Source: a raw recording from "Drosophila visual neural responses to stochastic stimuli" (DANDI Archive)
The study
The authors changed ion channel expression in single cell types of the fly motion-detection circuit and imaged neurons in the optic lobe of living Drosophila viewing visual stimuli, to ask how the timing of inputs to the direction-selective T4 and T5 cells sets speed tuning. T4 responds to light edges.

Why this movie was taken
It is one of many recordings in the collection, not chosen for what it shows, and may be uneventful. It films Tm3 neurons, excitatory medulla inputs to T4, in a female with RNAi against the potassium channel slowpoke in Tm3; the file label adds "Axons". The single grey panel is GCaMP6f fluorescence, brighter when calcium rises. The clip runs 0 to 59.69 s (195 frames, about 0.31 s apart), from raw frames 1-780 of 11577, 4 averaged per frame, so faster changes are blurred. The 13 Hz rate is the file's stated imaging rate; its series header says 3 Hz, taken as an error. The stimulus during this clip and the scale are not recorded. Stripes or uniform flicker are probably stray stimulus light. Frames appear already motion-corrected, so jumps and black margins can occur; 2 raw frames were shifted back. Light smoothing, fixed contrast, gamma 0.9, enlarged 2x; possibly rotated or mirrored. Bleaching is not corrected.

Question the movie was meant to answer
How does calcium in Tm3 neurons with slowpoke RNAi vary over time and place during a visual stimulus session?

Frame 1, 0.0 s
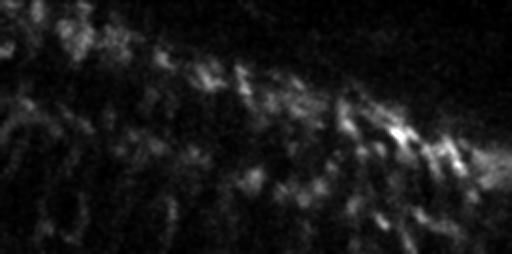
Tm3 neurons are columnar cells of the fly medulla, repeated across the map of visual space. In other work, each receives strong input from the lamina neuron L1, which is glutamatergic and inhibitory. When light increases, L1 hyperpolarizes and releases less glutamate, so Tm3 depolarizes, calcium enters, and its terminals in the deep medulla release acetylcholine onto T4. The timing of that excitation relative to T4's other inputs helps set which speeds T4 prefers. Here Tm3 expresses RNAi against slowpoke, a BK potassium channel opened by calcium and depolarization; losing it would probably weaken repolarization and prolong the calcium response, though one recording without a control cannot show this.

GCaMP6f reveals Tm3 processes in two roughly parallel layers: a brighter row of clustered arbors bordering nearly signal-free tissue, and a dimmer, patchier layer with thin neurites. The "Axons" label makes the bright row a good candidate for the deep medulla terminals, but the frame alone does not settle that. Fluorescence is uneven, with a few arbors toward one end of the bright row much brighter than their neighbours. Those columns may hold more calcium, or simply more indicator or membrane in focus; only changes over time can separate these.

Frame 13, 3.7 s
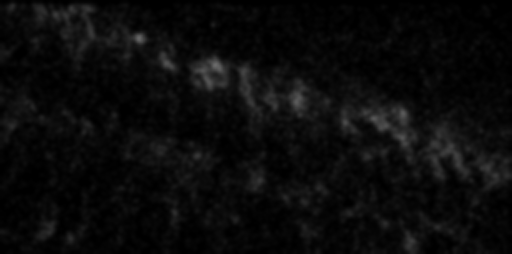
Tm3 calcium was probably elevated as the clip began and has now fallen toward a lower level. Fluorescence drops steeply within about 1.2 s in both layers, then stays low with only small fluctuations. The speed fits calcium being pumped out and buffered while GCaMP6f releases it, which in other neurons takes a few hundred milliseconds. One guess is that scan-laser onset gave the fly a light increment that excited Tm3 through reduced L1 inhibition, and that this excitation then adapted. The nearly signal-free tissue stays dark throughout, so no stray stimulus light marks the cause.

The loss is uneven: the brightest columns and the dimmer layer lose more than two-thirds of their signal, while a cluster midway along the bright row loses at most about half. This argues against uniform bleaching or a detector change as the sole cause, though a slight focus shift could contribute. Much of the earlier brightness at that end was therefore probably transient calcium rather than extra indicator. The decay cannot be attributed to slowpoke knockdown without a control.

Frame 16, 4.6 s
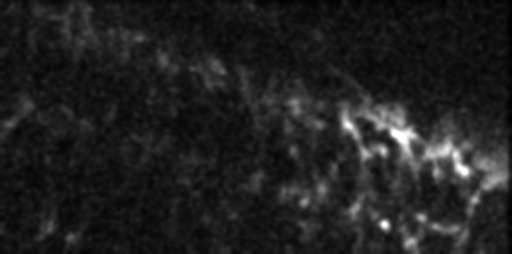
Tm3 neurons take in calcium together in a brief, spatially graded burst, probably in answer to a light step. GCaMP6f brightens through both layers at 4.0 s, in the same frame as the nearly signal-free tissue, which then stays bright through 4.6 s. If that background is stray stimulus light, a light increment reached all columns at once, lifting L1 inhibition so that Tm3 depolarized; a moving edge is unlikely because no group of columns starts clearly first. Columns near one end of the bright row climb further, peak at 4.3 s and keep about half of their gain at 4.6 s, when most other columns have lost two-thirds or more. Drive or responsiveness is therefore stronger and slightly longer there.

At 4.3 s a thin neurite running from the bright row into the nearly signal-free tissue, and a spot farther out, light up with the responsive columns and fade with them. They are probably Tm3 axons leaving for the lobula, as Tm axons do through the second optic chiasm (PMC6797552), so calcium rises there too. That would place the bright row at the inner medulla. The lingering signal could reflect GCaMP6f kinetics or continued input as easily as slowpoke knockdown.

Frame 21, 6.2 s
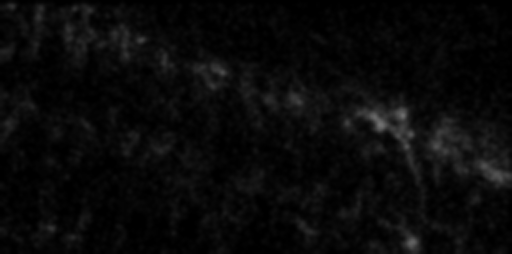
Tm3 neurons clear most of the calcium from their burst while the probable stimulus light is still on. The responsive columns lose most of their signal between 4.6 and 5.2 s, and the deflection then flattens through 5.8 s. The nearly signal-free tissue stays bright through 5.5 s, begins to dim at 5.8 s and is dark by 6.2 s, marking a light phase of about 2 s. Excitation of these cells had therefore probably adapted before the light ended, leaving pumps and buffers to remove calcium while GCaMP6f released it. The lingering signal noted at 4.6 s was short-lived and gives no evidence of a prolonged response from slowpoke loss.

Loss is uneven: some branches that were very bright nearly vanish, while one neighbouring arbor and its thin neurite stay visible. They may hold more indicator or resting calcium, respond for longer, or have moved into focus.

The dimming at 6.2 s is partly loss of stray light, not calcium leaving Tm3. Faint processes at the opposite end of the row become clearer in the same frame; a weak new response, a focus shift or the darker background could each explain this.

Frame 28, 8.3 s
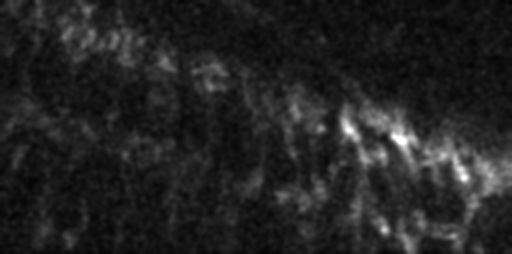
Tm3 neurons sit at low calcium until about 7.4 s, then take in calcium in a second burst, strongest in the same end of the bright row as the 4.3 s burst. GCaMP6f first rises there at 7.7 s, in a few arbors, then jumps through both layers by 8.0 s. By 8.3 s those columns remain bright, with some still gaining, while the far end and much of the dimmer layer have begun to fade. The repeat makes a regional difference in visual drive or responsiveness more likely than a chance fluctuation.

The nearly signal-free tissue also brightens at 8.0 s. If this is stray stimulus light, the dark-then-bright sequence fits an ON response: L1 inhibition lifts and Tm3 depolarizes. Added light cannot explain it all, because the gain is concentrated in arbors and starts before the background rises. The neurite seen at 6.2 s disappears and other arbor shapes emerge, so a focus shift probably contributes too.

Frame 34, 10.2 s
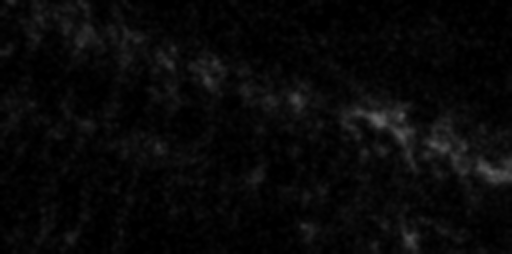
Tm3 neurons end their second burst quickly, even though light probably stays on. GCaMP6f in the most responsive columns drops steeply by 8.6 s and is mostly down by 8.9 s, with the dimmer layer fading too; both then stay low. The nearly signal-free tissue stays comparatively bright until 9.8 s and darkens only at 10.2 s. If that background is stray stimulus light, most Tm3 processes signal the light increment and then adapt, rather than tracking steady brightness. This is the second light phase in which calcium falls first. Such a transient would time T4's excitation to the passing edge.

The fast decay again shows no obvious prolongation, though slowpoke's effect cannot be judged without a control. A curved arbor and thin neurite, and an arbor at the extreme end of the row, remain visible until the light ends. They may carry a weaker sustained response, or resting fluorescence brought into focus. The final darkening brings no clear calcium rise, consistent with Tm3's ON preference.

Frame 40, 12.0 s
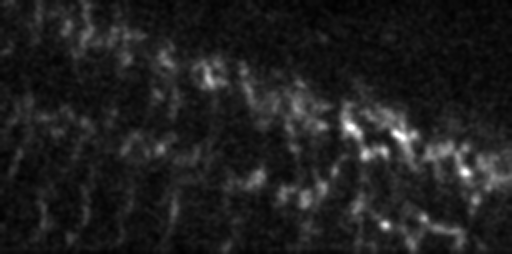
Tm3 neurons wait through a dark interval at low calcium, then take in calcium together in a third burst. GCaMP6f stays dim through 11.7 s, apart from modest gains in some mid-row arbors and dimmer-layer patches, then jumps through both layers by 12.0 s. The gain is again strongest in the same end of the bright row, supporting a consistent regional difference in drive, responsiveness or indicator.

The nearly signal-free tissue brightens in the same frame. Bursts now recur about every 4 s, and since 4.0 s the background has alternated at roughly 2 s bright, 2 s dark. If this is stimulus light, repeated light steps are likely. Each brightening would relieve L1 inhibition and re-excite Tm3.

Parallel neurites below the dimmer layer, probably columnar axons, emerge by 10.8 s without a general calcium rise, so focus has probably shifted or their calcium has recovered from a small dip. At 12.0 s they brighten sharply with the arbors, so calcium enters along these neurites too.

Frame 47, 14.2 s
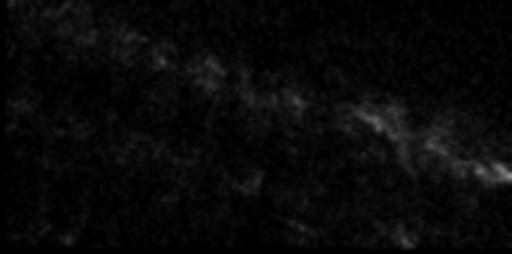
Tm3 neurons finish their third burst and settle to low calcium well before the probable light phase ends. GCaMP6f keeps climbing until 12.3 s in the responsive end of the bright row, while the opposite end and much of the dimmer layer have stopped rising or already fade. It then drops steeply through 12.6 and 12.9 s and stays low. The nearly signal-free tissue remains brighter until 13.8 s and darkens by 14.2 s, again without a clear calcium rise. If that background is stimulus light, this repeat strengthens the case for a transient ON response that adapts, probably through fading input together with calcium clearance.

The responsive end again outlasts its neighbours, suggesting stronger or longer drive there. The columnar axons follow the faster course, bright at 12.0 s and fading by 12.3 s. Movement contributes as well, because the image blurs at 12.3 s and the tissue is displaced at 12.6 s. One arbor at the extreme end stays visible to 14.2 s, perhaps from a sustained response, more indicator or a focus shift; its persistence alone says nothing about slowpoke.

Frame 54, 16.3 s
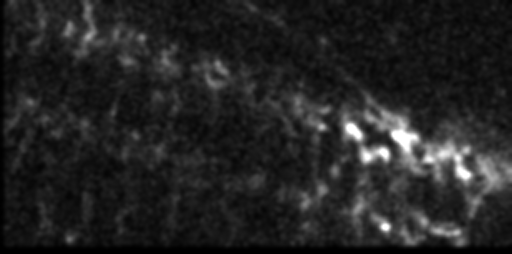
Tm3 neurons stay at low calcium through the probable dark phase, then take in calcium in a fourth burst, about 4 s after the third. GCaMP6f is low until 15.7 s, jumps through both layers at 16.0 s as the nearly signal-free tissue brightens, and climbs further by 16.3 s in the usual responsive end while the opposite end has levelled off. This again fits a light step relieving L1 inhibition, with stronger or longer drive in those columns.

Here the case for calcium is firmer: several arbors that light up at 16.0 s are already faintly outlined at 15.4-15.7 s, so they brightened largely in place. Nearby arbors of the dimmer layer rise too, suggesting the regional bias extends across layers. At 16.3 s the neurite in the signal-free tissue reappears exactly where it did at 4.3 s, again at the peak of the responsive columns, so it probably reports calcium in Tm3 axons heading for the lobula. The columnar axons, brightest at 16.0 s, are already fading, like the weakly responding columns.

The extreme-end arbor bright at 14.2 s had faded by 14.8 s, soon after darkness, so a local response that ended with the light or a focus shift fits better than high resting calcium.

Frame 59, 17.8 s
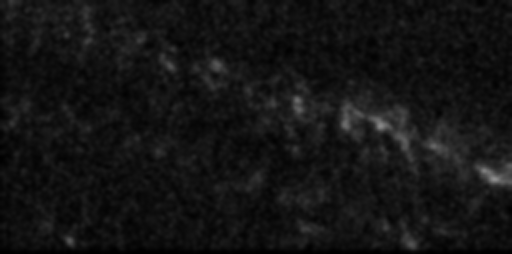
Tm3 neurons end their fourth burst within about 0.6 s, and calcium stays low while the probable light phase continues. GCaMP6f drops steeply in the responsive columns at 16.6 s and again at 16.9 s, then nearly levels off. Many of these arbors keep their outlines through the first drop, and nearby dimmer-layer arbors fade with them, so this decay is mostly calcium clearance rather than focus. The nearly signal-free tissue stays bright through 17.5 s and only begins to dim at 17.8 s, again fitting adaptation before the light ends.

From 16.9 s a curved arbor with a thin neurite stands out, much like the one left after the second burst; its signal may be unmasked as neighbours dim, sustained by continued light, or helped by a focus shift.

The extreme-end arbor again stays bright after its neighbours fade. A weaker response that lasts as long as the light, or light-locked movement, could explain it; slow clearance is less likely, since it had faded within about 0.6 s of the previous darkening. One arbor without a control cannot implicate slowpoke.

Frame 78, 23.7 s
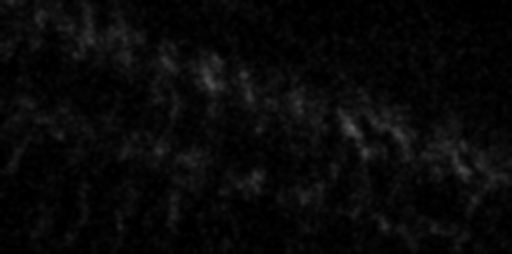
Tm3 neurons take in calcium in a fifth burst and clear it within another dark–light–dark cycle. The nearly signal-free tissue is dark from 18.2 s, brightens at 20.0 s and is dark again by 22.2 s. GCaMP6f jumps through both layers at 20.0 s, peaks at 20.3 s in the usual responsive end and falls steeply through 20.6 and 20.9 s, while the background stays bright. This keeps the 4 s rhythm and again fits an adapting ON response. A few responsive arbors brighten at 19.4–19.7 s, still in darkness; axons sharpen simultaneously, so focus probably contributes, although a small calcium rise remains possible.

Two time courses separate. Columnar axons brighten at 20.0 s, fade by 20.6 s and recover faintly in the dark. The extreme-end arbor and spots beyond the dimmer layer instead stay bright through the light and fade within about 0.6 s of darkness. In other work Tm3-type ON responses have a peak and a plateau, with the GABA receptor Rdl mainly supporting the plateau (PMC6845231). A sustained calcium response in some processes is therefore possible. Light-locked movement could also contribute, because one mid-row cluster changes shape with the light.

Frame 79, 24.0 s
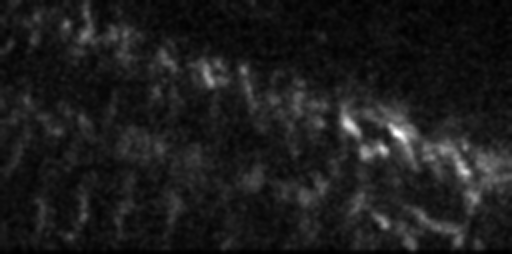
Tm3 neurons take in calcium in a sixth burst, again 4 s after the last. GCaMP6f jumps within one frame as the nearly signal-free tissue brightens, so if that background is stimulus light, another light step has probably relieved L1 inhibition and depolarized Tm3.

The gain is steepest in the usual responsive end, where the arbors faintly outlined at 23.7 s brighten largely in place, and nearby dimmer-layer processes join them. Mid-row clusters and the opposite end gain much less, again pointing to regional differences in drive, responsiveness or indicator.

The columnar axons, faint at 23.7 s, brighten in the same frame along their visible length. Calcium therefore probably rises in the neurites as well as in the arbors of both layers, as expected if depolarization spreads through the whole cell. Sharper outlines and a newly distinct spot beside one responsive arbor still allow a small focus contribution.

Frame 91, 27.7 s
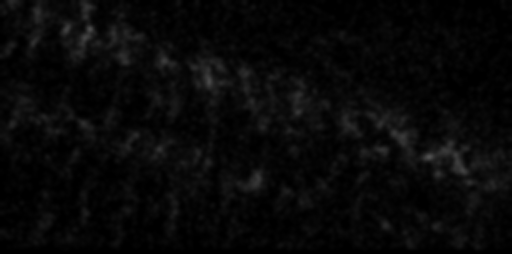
Tm3 neurons clear the calcium from this burst while the probable light phase is still on, then stay low through the following dark. In the responsive end, GCaMP6f peaks at 24.3 s and is still about half raised at 24.6 s, although the opposite end and much of the dimmer layer have largely faded. It is mostly down by 25.2 s, taking nearby dimmer-layer processes with it. The nearly signal-free tissue stays bright through 25.8 s and is dark by 26.2 s, so this cycle again fits an adapting ON response that lasts longest in those columns.

The columnar axons, bright at burst onset, have faded by 24.6 s, sharing the brief course of the weakly responding columns. Their calcium has probably been cleared early, though movement may help hide them. A blank margin at 26.5 s shows that motion correction shifted that frame, so the tissue probably moved soon after the light ended.

By 27.7 s, still in darkness, the axons faintly return and arbors along the row sharpen, including at the weakly responding end. Focus returning to its pre-burst plane explains this best, though a slight calcium rise remains possible.

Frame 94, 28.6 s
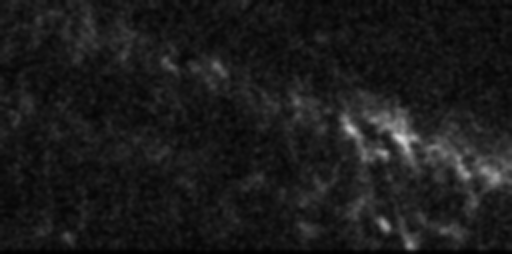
Tm3 neurons complete the rise and much of the fall of another burst, starting 4 s after the last. GCaMP6f jumps through both layers at 28.0 s as the nearly signal-free tissue brightens, fitting another light step that relieves L1 inhibition. The responsive end climbs to a peak at 28.3 s, while the opposite end has nearly stopped rising; both then drop by 28.6 s, with the background still bright. Calcium clearance therefore again starts within the probable light phase, as expected if excitation adapts.

The strongest arbors, and dimmer-layer processes beside them, keep their outlines through rise and fall, so most of this change is calcium. Columnar axons brighten at 28.0 s, weaken at 28.3 s and are nearly gone by 28.6 s, so their calcium transient is briefer than that of the responsive end. The extreme-end arbor stays relatively bright, as in earlier light phases; a sustained local response or a light-locked focus shift could each explain it.

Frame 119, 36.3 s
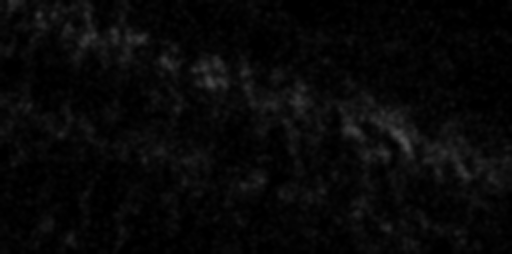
Tm3 neurons finish clearing calcium from the last burst and then rest, apparently because the repeating light steps have stopped. By 29.8 s GCaMP6f has fallen steeply while the nearly signal-free tissue is still fully bright; that tissue is dark from 30.2 s onward. The earlier rhythm predicted light steps near 32 and 36 s, yet no frame between 30.2 and 36.3 s shows either a brighter background or a burst. The loss of both together supports visually driven bursts rather than an intrinsic 4 s rhythm in Tm3.

At rest, the responsive end is about as dim as the mid-row clusters, so extra indicator alone is unlikely to explain its larger bursts; stronger drive or responsiveness fits better. The extreme-end arbor disappears and columnar axons return in darkness, clearest near 32.6 s. Small later changes in arbor outlines are probably focus shifts, not calcium events.

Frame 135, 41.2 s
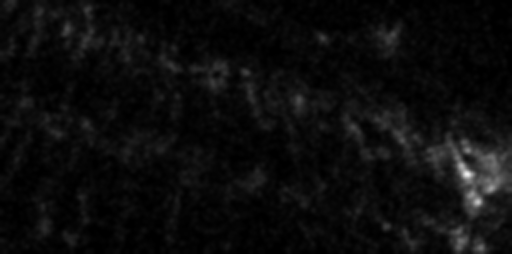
Tm3 neurons rest through about 40.3 s, then a few columns at one end of the bright row take in calcium while the rest stay quiet. The earlier rhythm predicted another common burst near 40 s, but none appears, supporting the view that the light steps have stopped. In that end group GCaMP6f edges up at 40.6–40.9 s and is strongly raised by 41.2 s, with dimmer-layer processes beside it, whereas arbors a few columns away keep their resting brightness and outlines. A focus shift alone would not readily spare them.

The nearly signal-free tissue remains dark apart from two spots that brighten with the end columns. One lies where a spot lit up at the peaks of most earlier bursts, so they are probably Tm3 axons heading for the lobula, carrying the same calcium rise. Because Tm3 columns map visual space, a local light increment fits best, lifting L1 inhibition in only some columns. It could be an edge or bar entering their receptive fields, but too few columns are active to show movement; spontaneous local activity is also possible.

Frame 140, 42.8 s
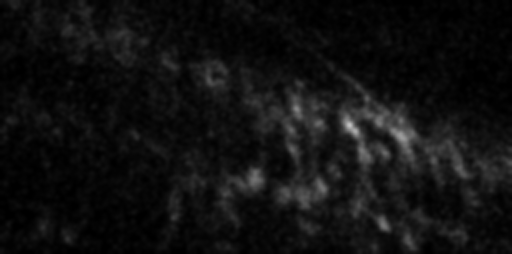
Tm3 neurons now take in calcium column after column rather than all at once, which strengthens the moving-edge reading of 41.2 s. GCaMP6f surges in the end columns by 41.5 s, reaches the neighbouring responsive columns by 41.8 s, then more central ones at 42.2 and 42.5 s, with dimmer-layer processes joining roughly in step. A second, weaker group lights up in the middle of the row at 41.8 s and extends to the opposite end at 42.2 s, before the gap between the groups fills in.

Because columns map visual space, two fronts travelling the same way fit several edges or bars, or a drifting pattern, successively relieving L1 inhibition. One wave spreading from cell to cell would not readily skip columns, though spontaneous activity is not excluded. The nearly signal-free tissue stays mostly dark, so a full-field flash is unlikely.

Most columns are fading by 42.5 s and dim by 42.8 s, with central ones lingering, as expected if they were excited later. Such staggered transients could give T4 ordered inputs.

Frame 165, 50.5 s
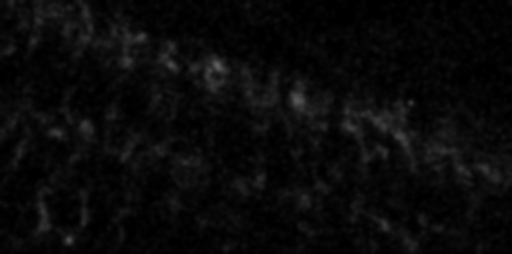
Tm3 neurons clear the calcium from the travelling response and then rest for the next several seconds. GCaMP6f is low throughout the responsive end by 44.0 s, including in the central columns that were excited later, and dimmer-layer clusters beside them almost disappear. No column holds raised calcium for long, so there is again no obvious prolongation, though without a control this says little about slowpoke.

No frame from 44.0 to 50.5 s shows another front or common burst, and the nearly signal-free tissue stays dark. Any edge or pattern had therefore probably left these receptive fields or stopped.

Some arbors sharpen by 49.2 s, and columnar axons absent at 42.8 s are clear by 50.5 s. A focus shift could explain this, because outlines change without a common rise, although dimmer-layer processes at the opposite end also edge up at 50.5 s, so a small local calcium gain is possible. Mid-row clusters now equal or exceed the responsive end, again favouring drive or responsiveness over extra indicator there.

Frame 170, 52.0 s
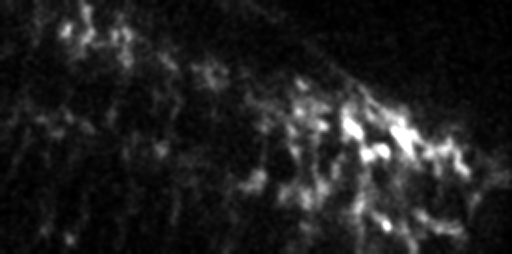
Tm3 neurons take in calcium in sequence again, but now in the reverse order from 41-43 s. After rest through 51.1 s in most columns, GCaMP6f rises at 51.4 s in mid-row arbors and, more strongly, in a dimmer-layer cluster with a neurite below it. By 51.7 s the signal has spread into the responsive columns, and by 52.0 s it surges in columns farther toward that end, while the first cluster is already fading.

An edge or pattern moving the opposite way across visual space fits best, lifting L1 inhibition in successive columns. The nearly signal-free tissue stays mostly dark, arguing against a full-field flash. A separate group near the opposite end, where dimmer-layer processes had edged up since 50.5 s, lights up from 51.7 s, skipping quiet columns, so several edges are possible.

Processes bridging the two layers brighten too, suggesting calcium rises throughout individual columnar cells. The dimmer-layer cluster that leads here was among the last to respond at 42.5 s, which fits tilted columns better than earlier activation of that layer. Many arbors brighten in place, and the neurite along the border lights up with them, as at the peaks of earlier bursts, so it probably reports calcium in departing axons rather than a focus shift.

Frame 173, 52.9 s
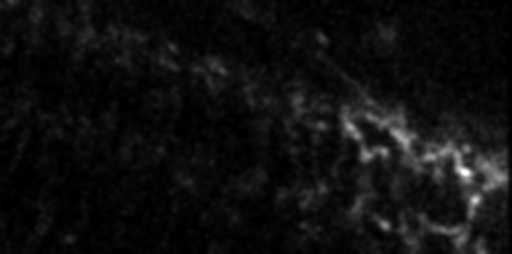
Tm3 neurons complete the reversed sequence as calcium reaches the last columns at the responsive end, then clears in roughly the order it arrived. At 52.3 s GCaMP6f surges in the outermost arbors of the bright row and in dimmer-layer processes beside them, while the more central columns that led are already falling. By 52.6 s the whole end is fading, and by 52.9 s only the outermost part stays strongly raised. An edge or pattern leaving these receptive fields would fit, with each column excited briefly before pumps and buffers remove its calcium.

The separate group near the opposite end fades by 52.3 s. The weakly responding columns between it and mid-row rise only slightly, at 52.0 s or just after, later than its outermost columns. That order hints at a second front moving the same way, but the signal is too small to prove it.

The extreme-end arbor lights up in sequence with its neighbours and fades with them, without the plateau it showed during light phases, so calcium drives it here. The spot in the signal-free tissue at 52.3 s brightens with these outer columns, as it did at 41.2 s, and probably marks their axons. The lingering outer signal matches late activation and needs no slowpoke effect.

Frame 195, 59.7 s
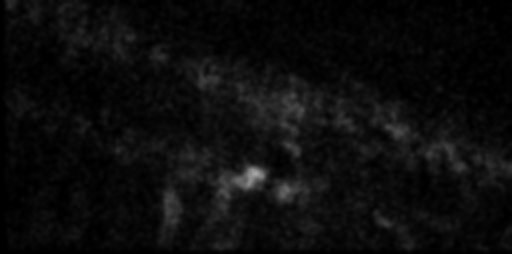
Tm3 neurons clear the calcium from the reversed sequence, rest for several seconds, then take in calcium in a few mid-row columns as the clip ends. By 54.2 s GCaMP6f has fallen to a low level across the responsive end, including the outermost arbors activated last, so again no column shows obviously prolonged calcium. Without a control, this does not measure slowpoke's effect.

At 59.7 s a dimmer-layer cluster and neighbouring spot brighten strongly, along with thicker processes running away from the bright row, probably columnar axons; the mid-row arbors opposite gain modestly. The responsive end stays near rest. This resembles the opening of the 51.4 s sequence, so another edge or pattern may be entering these receptive fields, but one frame cannot show its direction. The nearly signal-free tissue remains dark, arguing against a full-field flash. A blank margin indicates movement, which may sharpen or displace some processes, but would not readily explain so strong and local a gain.

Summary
Tm3 neurons convert brightening into brief excitation of T4. In other work, light hyperpolarizes L1, lifting its glutamatergic inhibition so that Tm3 depolarizes, with GABAergic inhibition also shaping the response (PMC6845231); calcium then enters and acetylcholine is released. Here, calcium was high at 0.0 s and had fallen by about 1.2 s. Seven common bursts then began at 4.0, 8.0, 12.0, 16.0, 20.0, 24.0 and 28.0 s, each as the background brightened for about 2 s. Most of each rise decayed within about a second while the background stayed bright, as expected of an adapting ON response to light steps. From 30.2 to about 40.3 s both background light and bursts were absent. At 41.2–42.8 s calcium rose column after column from the responsive end, and at 51.4–52.9 s in the opposite order, probably as edges or patterns crossed the mapped visual field. Neurites and spots in the nearly signal-free tissue, probably axons leaving for the lobula, lit up with most bursts and with both fronts. Mid-row columns and probable axons brightened again at 59.7 s.

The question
The movie answers this partly. Over time, Tm3 calcium varies as short transients on a low baseline: low at 10.2 and 23.7 s, high in bursts such as 8.3, 12.3 and 28.3 s. Over space, common bursts involve both layers but are strongest at one end of the bright row, whereas later activity is local and sequential, starting at that end at 41.2 s and mid-row at 51.4 s. The stimulus is inferred from background light and was not recorded, focus shifts alter amplitudes, and averaging blurs fast kinetics. Without a matched control, the movie cannot show what slowpoke knockdown changes; no prolonged response was obvious.

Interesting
1. Calcium in most arbors decays before each probable light phase ends (for example 8.6–9.8, 12.6–13.8 and 25.2–25.8 s). This could reflect adaptation in L1 or Tm3, or lateral inhibition. I am confident of the timing, but not of the cause. Test it with recorded light steps of varied duration and size, imaging voltage in L1 and Tm3, with and without slowpoke RNAi.

2. Common bursts are larger at one end of the row and peak up to 0.3 s later there, although resting brightness is similar to mid-row. The later fronts excite mid-row dimmer-layer processes about three times as strongly as the second to seventh bursts did, but the responsive end only about 1.5 times. Surround inhibition that weakens responses to full-field light could contribute, as could uneven screen light or contrast. I am fairly confident of the differences, not of the cause. Test it by mapping receptive fields, varying spot size at equal local contrast and adding a calcium-independent marker.

3. Columnar axons brighten briefly at burst onset, while the extreme-end arbor and a few spots stay bright until the light ends and fade within about 0.6 s of darkness. Some processes may carry a sustained response, or light may trigger movement that shifts the focal plane. I am confident of the two time courses, but cannot separate the causes. Test it by filming the fly while imaging volumes with a structural marker.

